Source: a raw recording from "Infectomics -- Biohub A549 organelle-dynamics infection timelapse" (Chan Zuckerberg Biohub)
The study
Live human A549 lung adenocarcinoma cells carrying a fluorescent organelle reporter and a viral-infection sensor are filmed with label-free and light-sheet fluorescence microscopy (Mantis), uninfected or infected with a flavivirus. With this marker there are six uninfected fields (well B1) and six Zika fields at MOI 5 (well B2).

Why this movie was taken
It is one uninfected control field, with no virus or vehicle added; it was not chosen for what it shows and may be uneventful. Top: fluorescence, green = TOMM20 (mitochondria), magenta = mCherry infection sensor. From general knowledge, not the record, such sensors are anchored in the endoplasmic reticulum and move into the nucleus once cut by the viral protease. Bottom: label-free phase, same field, one plane. 66 frames, 30 min apart, 3.5 to 36 h after the other wells were infected; 0.186 µm per pixel, each panel about 167 by 111 µm. Fluorescence is a projection that may not span the cells' whole depth, at gamma 0.7 and fixed contrast; bright parts can saturate. Bleaching, drift and focus are uncorrected. Fields of a well may overlap, so they are not independent replicates.

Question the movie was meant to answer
Without virus, do the mitochondria, the sensor's brightness and location, and the cells' shape, number and behaviour change over this period, and how?

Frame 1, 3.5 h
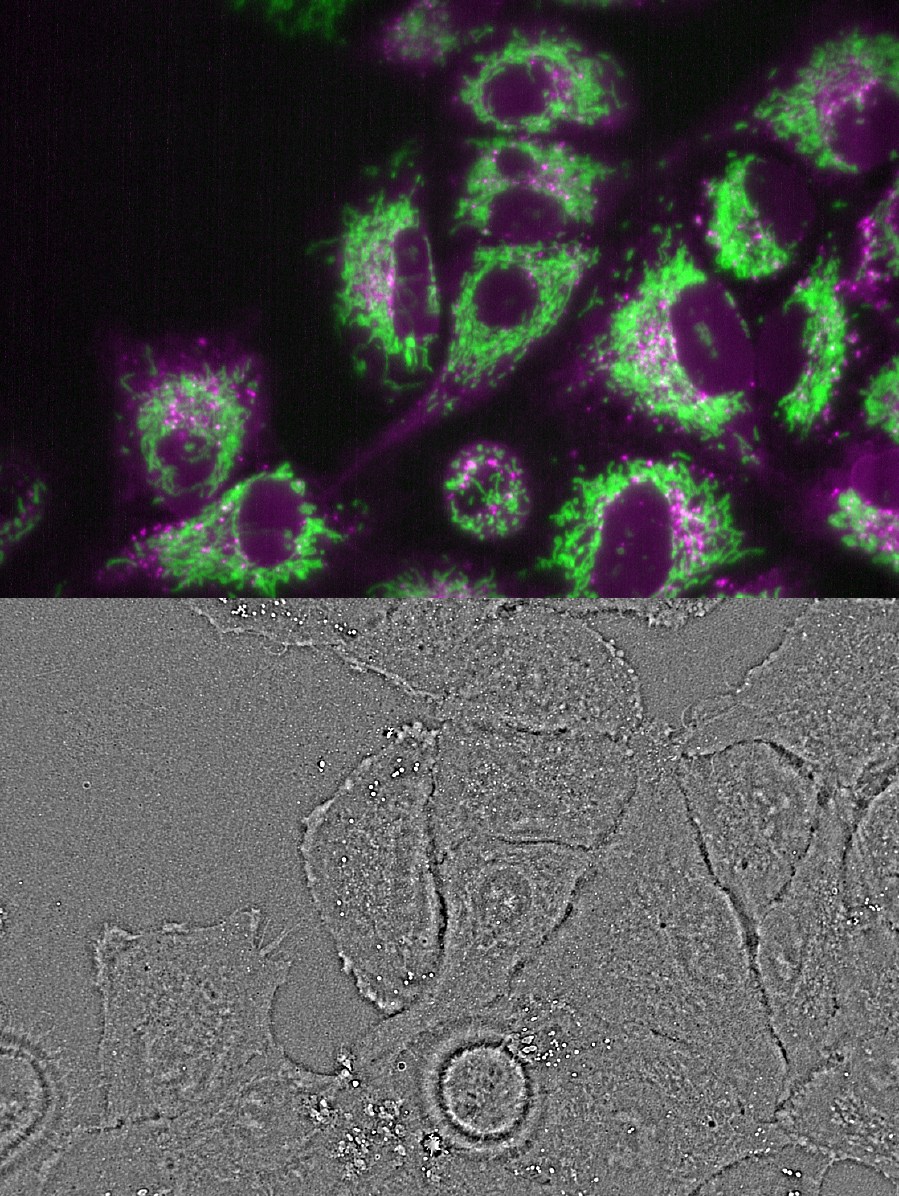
These are A549 cells, lung adenocarcinoma cells that grow as a spreading epithelial sheet, and here they form a patch with a free edge facing bare substrate. TOMM20, an import receptor of the outer mitochondrial membrane, reports the mitochondrial network that fusion, fission and microtubule transport continually reshape. The mCherry sensor should be tethered to the ER until a flaviviral protease frees it to enter the nucleus, as in a published reporter of this design (PMC9640912). With no virus present, this field tests how much both readouts change through ordinary growth, migration and division.

The cells look healthy. Flat cells abut along well-defined borders, and edge cells extend ruffled margins. Their mitochondria are mostly tubular and packed around the nucleus, in several cells as a crescent on one side. The sensor is not purely reticular even now: a dim haze fills cytoplasm and nuclei, in the nucleus at roughly half to three quarters of the level in the perinuclear cytoplasm, so faint nuclear mCherry alone cannot mean infection. Its bright puncta cluster among the perinuclear mitochondria and are probably lysosomes holding acid-resistant mCherry, though aggregates are possible.

One cell has rounded up, with short mitochondria and puncta scattered around a mitochondrion-poor centre, and a second rounded cell is cut by the left margin. Both are probably in mitosis, since mitochondria in the fully visible one remain intact threads, but only division or later blebbing will separate this from early death.

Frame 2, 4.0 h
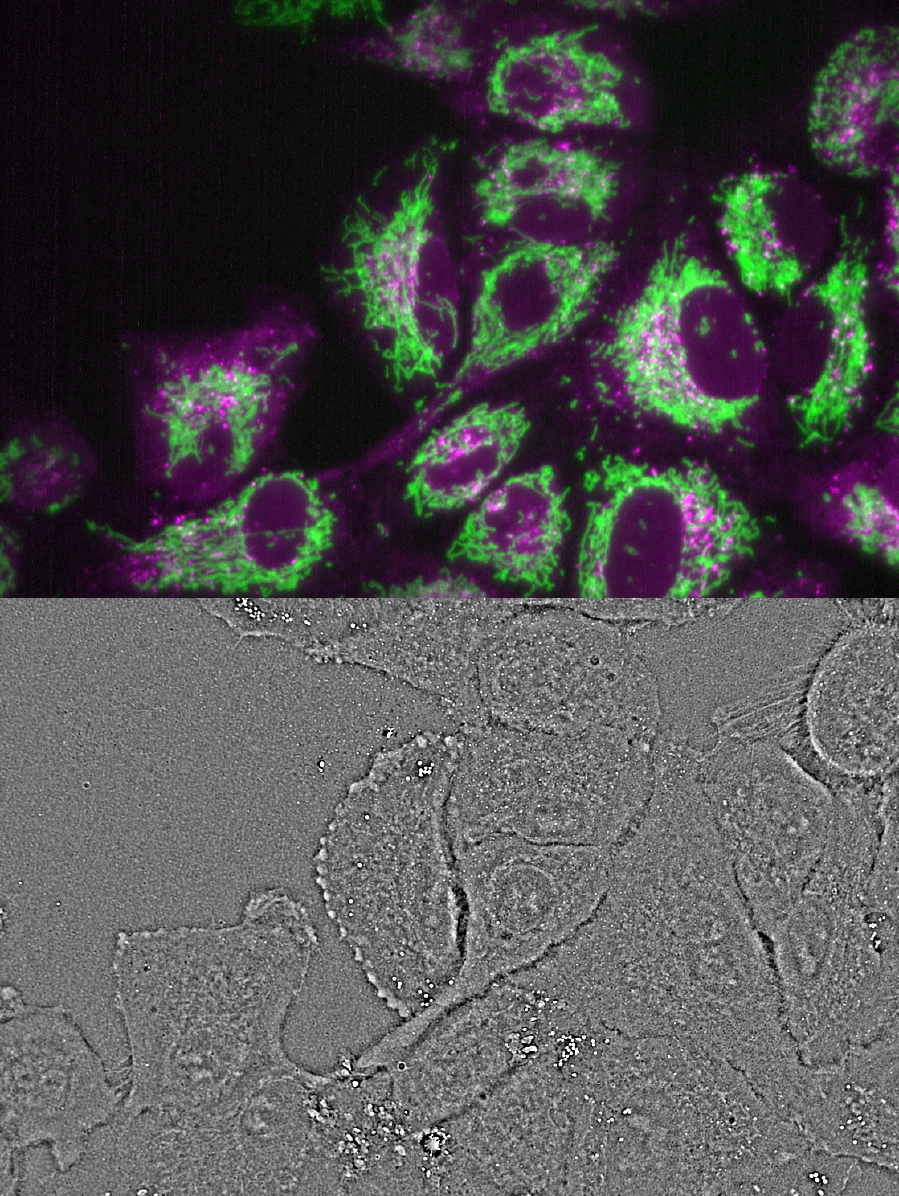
The rounded cell has divided, which settles the earlier question in favour of mitosis over death. Where one sphere stood, two smaller cells now lie side by side, already flattened and with nuclei reformed. Chromosome separation, cytokinesis and the start of respreading all fell within this half hour, so the cell was probably near metaphase at 3.5 h. Both daughters inherited mitochondria and sensor puncta. Their mitochondria are again elongated and wrapped around the nuclei, as expected when Drp1-driven mitotic fission is relieved and interphase microtubules return. Sensor haze fills the new nuclei without any virus, perhaps because freely diffusing mCherry re-enters after the envelope reforms.

The rounded cell at the left margin has also gone: a small flat cell with a broad, fresh lamella lies in its place, so it probably divided too, with any sister out of view. A third cell, at the opposite side of the patch, has now rounded up, leaving retraction fibres attached to the substrate, with dispersed short mitochondria. It is probably entering mitosis. A cell at the free edge pushes out a ruffled lamellipodium, while interphase neighbours keep their perinuclear networks.

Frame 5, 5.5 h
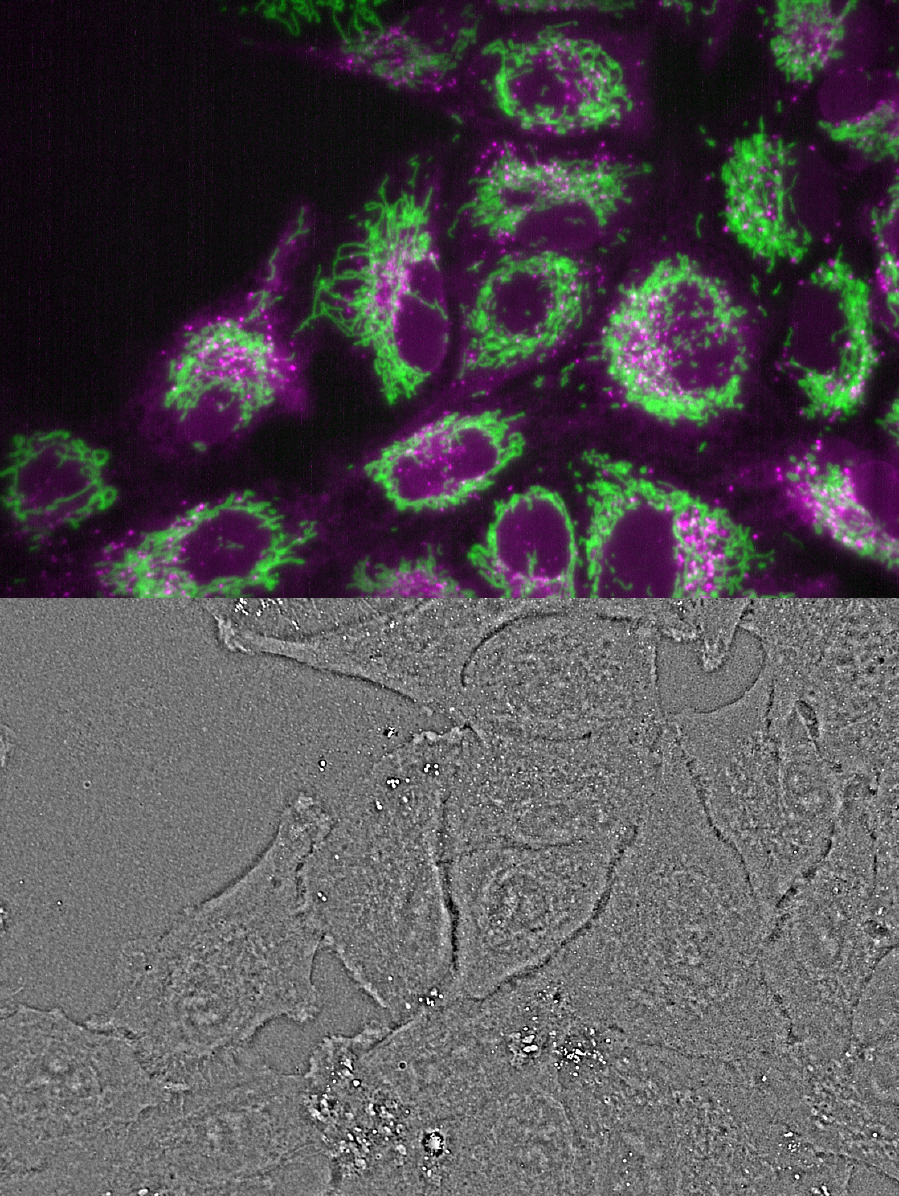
The cell that rounded at 4.0 h has also divided, so its rounding was mitotic. Its surface blebbed vigorously at 4.5 h, as cortical contraction often does around cytokinesis, and by 5.0 h flat cells had replaced the sphere. The pair born earlier keep recovering: their nuclei enlarge and mitochondria clear from over them into perinuclear networks, probably as the cells respread. The small cell at the left margin does the same, its mitochondria gathering into a ring around a growing nucleus.

At the free edge, a cell has polarised into a long protrusion that reaches its neighbour, nearly closing the gap between them. Mitochondrial threads extend into the protrusion once it has formed, presumably along microtubules. A spindle-shaped cell does the opposite: its tail persists to 4.5 h, then retracts, and its mitochondria draw into a ring around the nucleus, suggesting adhesion release and actomyosin contraction.

In one large, still flat cell, short mitochondria and sensor puncta progressively spread over the nucleus, through rearrangement or possibly early preparation for mitosis. The nuclear sensor haze shows no clear rise.

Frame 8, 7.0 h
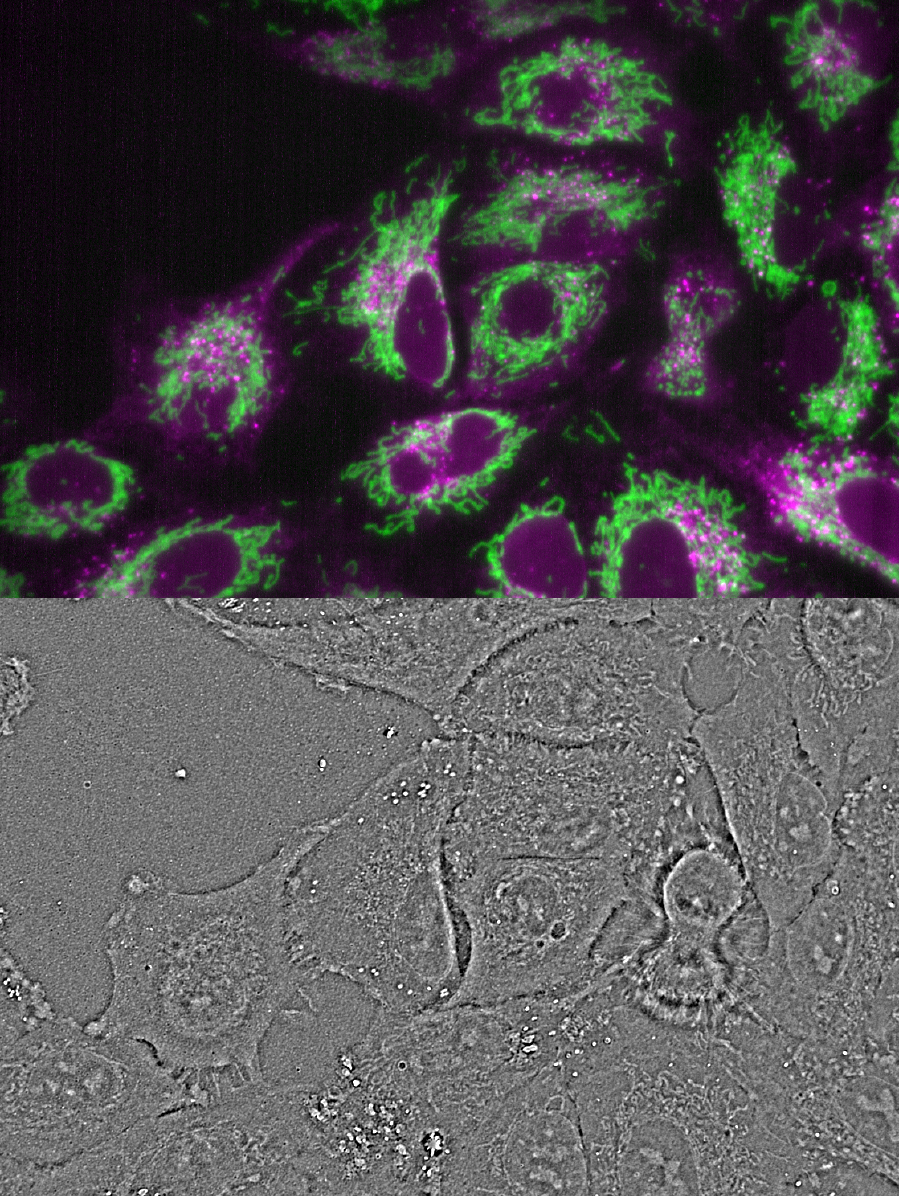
The large flat cell is now in cytokinesis, which makes the earlier spread of its mitochondria most likely preparation for mitosis. It stays flat at 6.0 h. By 6.5 h it has pulled away from its neighbours into a taut triangle, its mitochondria are short and dispersed, and its sensor puncta have gathered centrally. If these are lysosomes, they may be collecting near the forming spindle as the microtubules reorganise. At 7.0 h two lobes meet at a narrow waist, presumably an actomyosin contractile ring, with retraction fibres still anchoring them. Mitochondria and puncta occupy both lobes and the waist, so both daughters should inherit them; their dimness may only reflect rounding beyond the projected depth.

At the free edge, the polarised cell withdraws mitochondria from its protrusion by 6.0 h and broadens against its neighbour. The slender process present at 7.0 h carries sensor but almost no mitochondria. Other cells keep tubular perinuclear networks, with no clear shift of sensor into nuclei.

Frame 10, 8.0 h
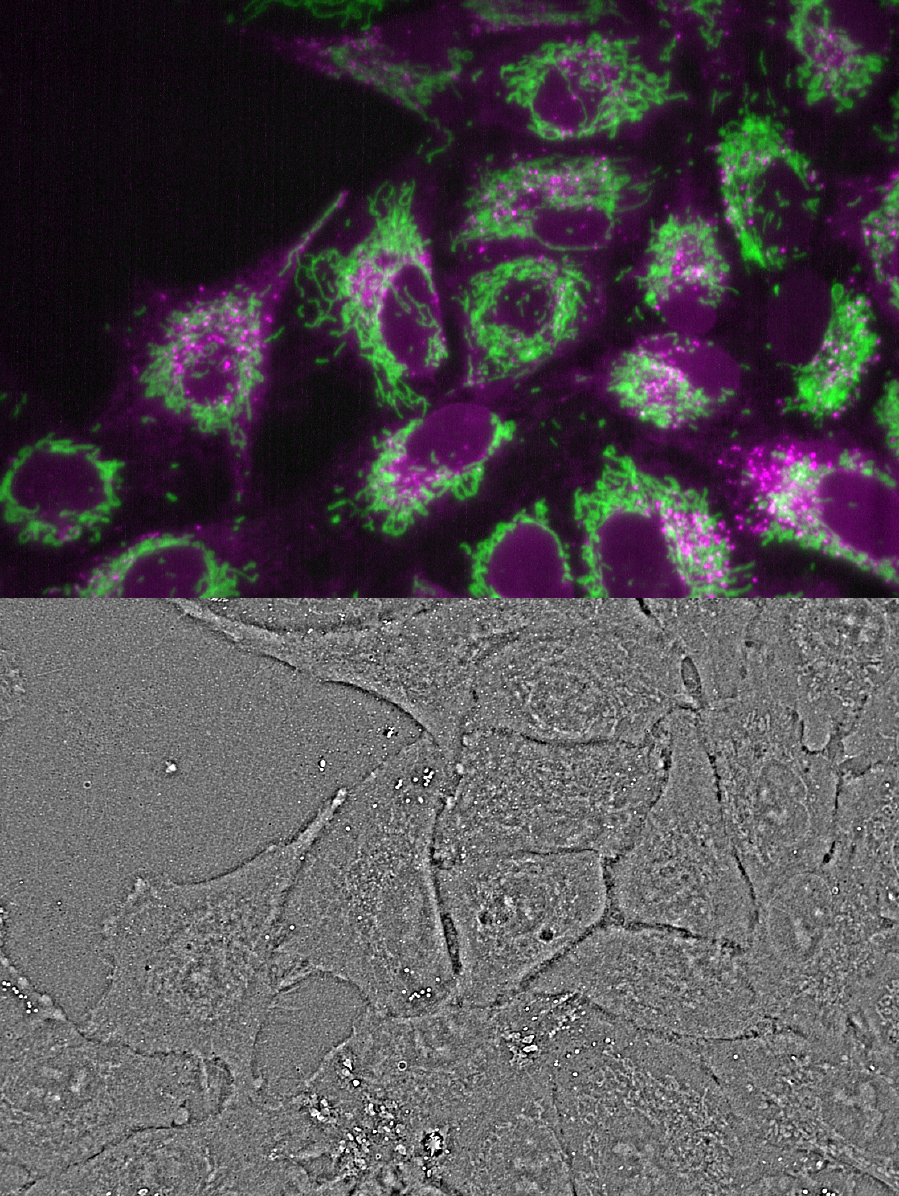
The dividing cell has completed mitosis, and its daughters are rebuilding interphase architecture quickly. By 7.5 h both are flat, have reclaimed the gaps left by rounding, and share a straight new border. Their compact nuclei face each other, while sensor puncta cluster on each nucleus's far side, mirroring one another across the division plane. If the puncta are lysosomes, dynein may be gathering them at centrosomes still near the former spindle poles. By 8.0 h these clusters have loosened, the nuclei are larger and largely free of mitochondria, and mitochondrial threads form asymmetric perinuclear networks. TOMM20's rapid recovery supports rounding, not mitochondrial loss, as the cause of the earlier dimness. Sensor haze again fills newly formed nuclei without virus.

At the free edge, a long mitochondrial thread now enters the slender process that was almost empty at 7.0 h, probably along microtubules. Mitochondria also appear over several other nuclei at once; a shift in imaged depth is likelier than synchronised mitotic entry.

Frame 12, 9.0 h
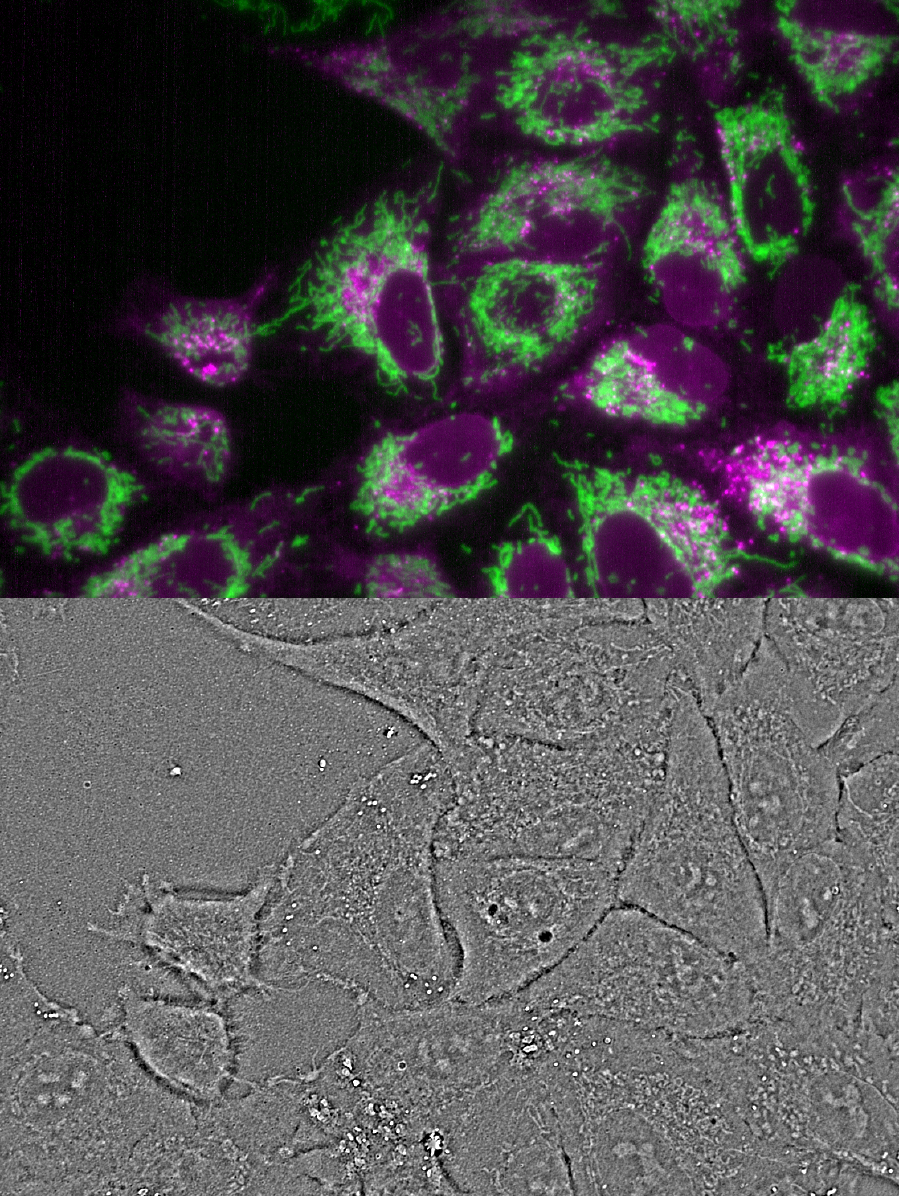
The free-edge cell has divided, so its outward protrusion gave way to mitosis. At 8.0 h it is still flat with its slender process. By 8.5 h the process is withdrawn and the cell is nearly spherical on retraction fibres, with mitochondria and sensor puncta ringing a dark centre. That centre has lost the nuclear sensor haze, suggesting envelope breakdown, with chromosomes and spindle excluding the organelles.

By 9.0 h two small daughters, fringed with retraction fibres, meet at a narrow contact, possibly a persisting midbody bridge. Both hold mitochondria and puncta, and mitochondrial threads are already elongated. In the upper daughter puncta lie on both sides of a narrow dark band, a row on its far side and a bright clump facing the sister; in the lower one they flank a small dark spot. The dark areas are probably still-compact chromatin, so organelles surround the chromosomes before any one-sided cluster forms. This differs from the previous pair at 7.5 h, which had already rebuilt nuclei, and probably reflects an earlier stage.

The neighbour spreads mitochondrial threads toward the upper daughter, probably along microtubules. Fewer mitochondria cross its nucleus, and elsewhere interphase networks persist without a clear nuclear sensor rise.

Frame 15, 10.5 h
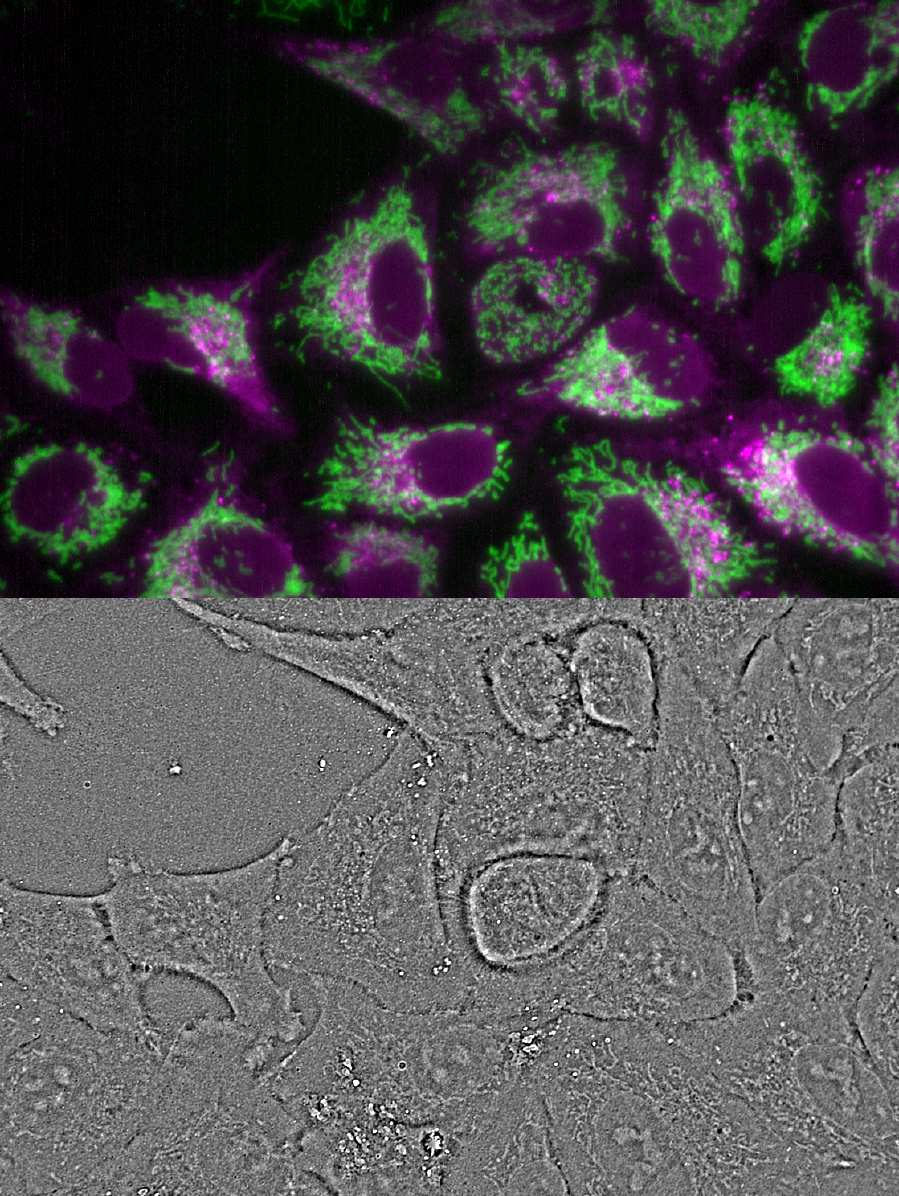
Two more cells in the patch enter mitosis while the free-edge daughters return to interphase, so this uninfected population is still cycling actively. A flat cell draws its mitochondria over its nucleus by 9.5 h, rounds into a sphere with mitochondria and sensor puncta ringing a dark centre at 10.0 h, and is two still-rounded daughters at 10.5 h. A second cell, separated from it by one interphase cell, is flat at 10.0 h and rounded by 10.5 h, its mitochondrial ring now broken into short, dispersed pieces, consistent with Drp1-driven mitotic fission. A thin line across it in phase may be the chromosome plate.

The free-edge daughters spread and nearly close the gap beside them. Their nuclei, again filled with sensor haze, face each other, and puncta and mitochondria come to lie mostly on the far sides, as in the earlier pair: the one-sided cluster forms as the nucleus is rebuilt. The upper daughter's advancing protrusion carries sensor before mitochondria. No interphase nucleus shows a clear sensor rise.

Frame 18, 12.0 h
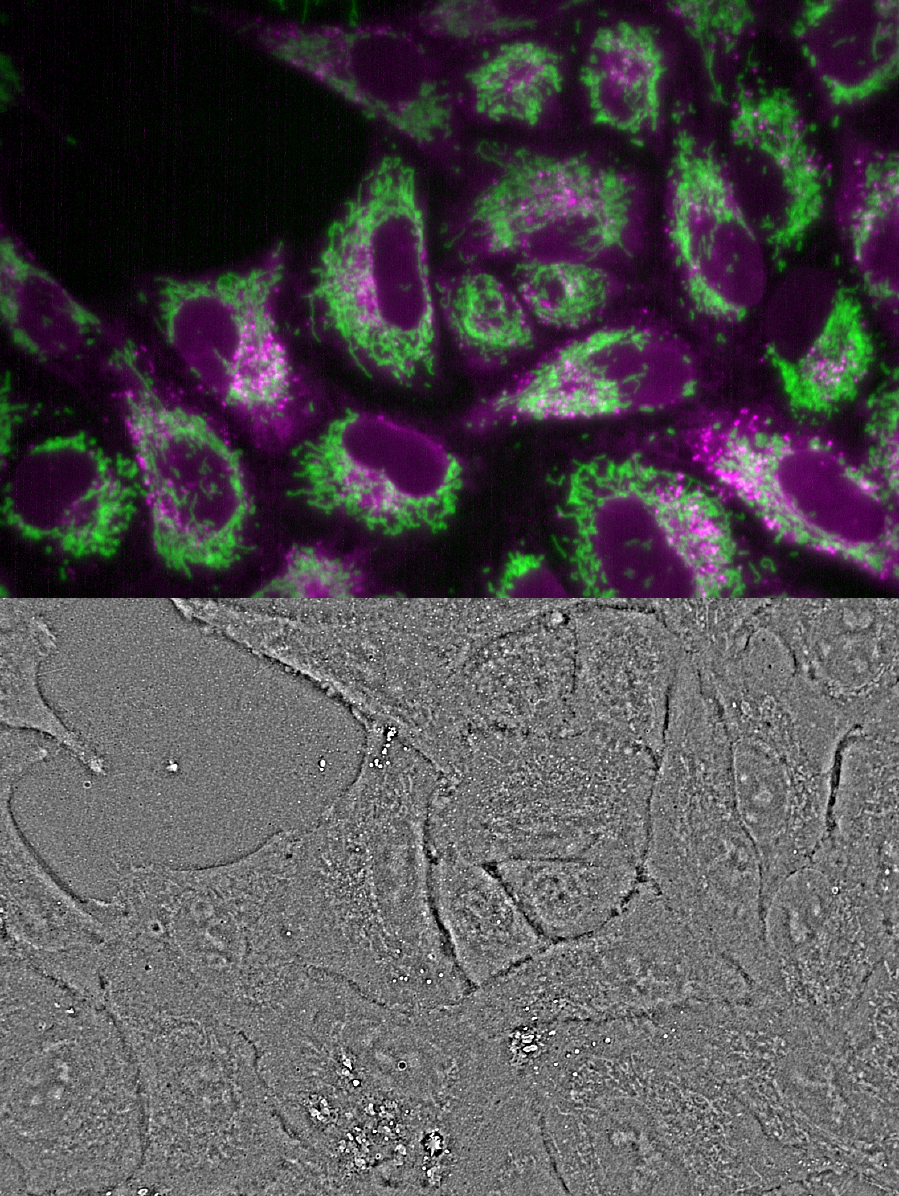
Both mitoses end in orderly re-entry into interphase, and the rounded lower cell had indeed been in metaphase. It is two small spheres by 11.0 h; these flatten, and by 12.0 h share a straight border and have nucleoli visible again in phase. Their scattered short mitochondria lengthen and gather into rings around the nuclei, as fusion and interphase microtubules presumably recover. The upper pair, about half an hour ahead, is already flat at 11.0 h, and its networks become denser.

At the free edge, the small gap has closed by 11.5 h. The earlier sisters move apart, and mitochondrial threads from the cell below reach up toward the closed gap, probably following protrusion along microtubules. Another cell extends a broader protrusion onto the remaining bare substrate.

One central nucleus becomes bean-shaped around the sensor puncta, perhaps indented by a centrosome-centred organelle cluster. Mitochondria now cover the nucleus above the new daughters; that cell remains flat, so mitotic preparation is only a possibility. Nuclear sensor shows no clear rise.

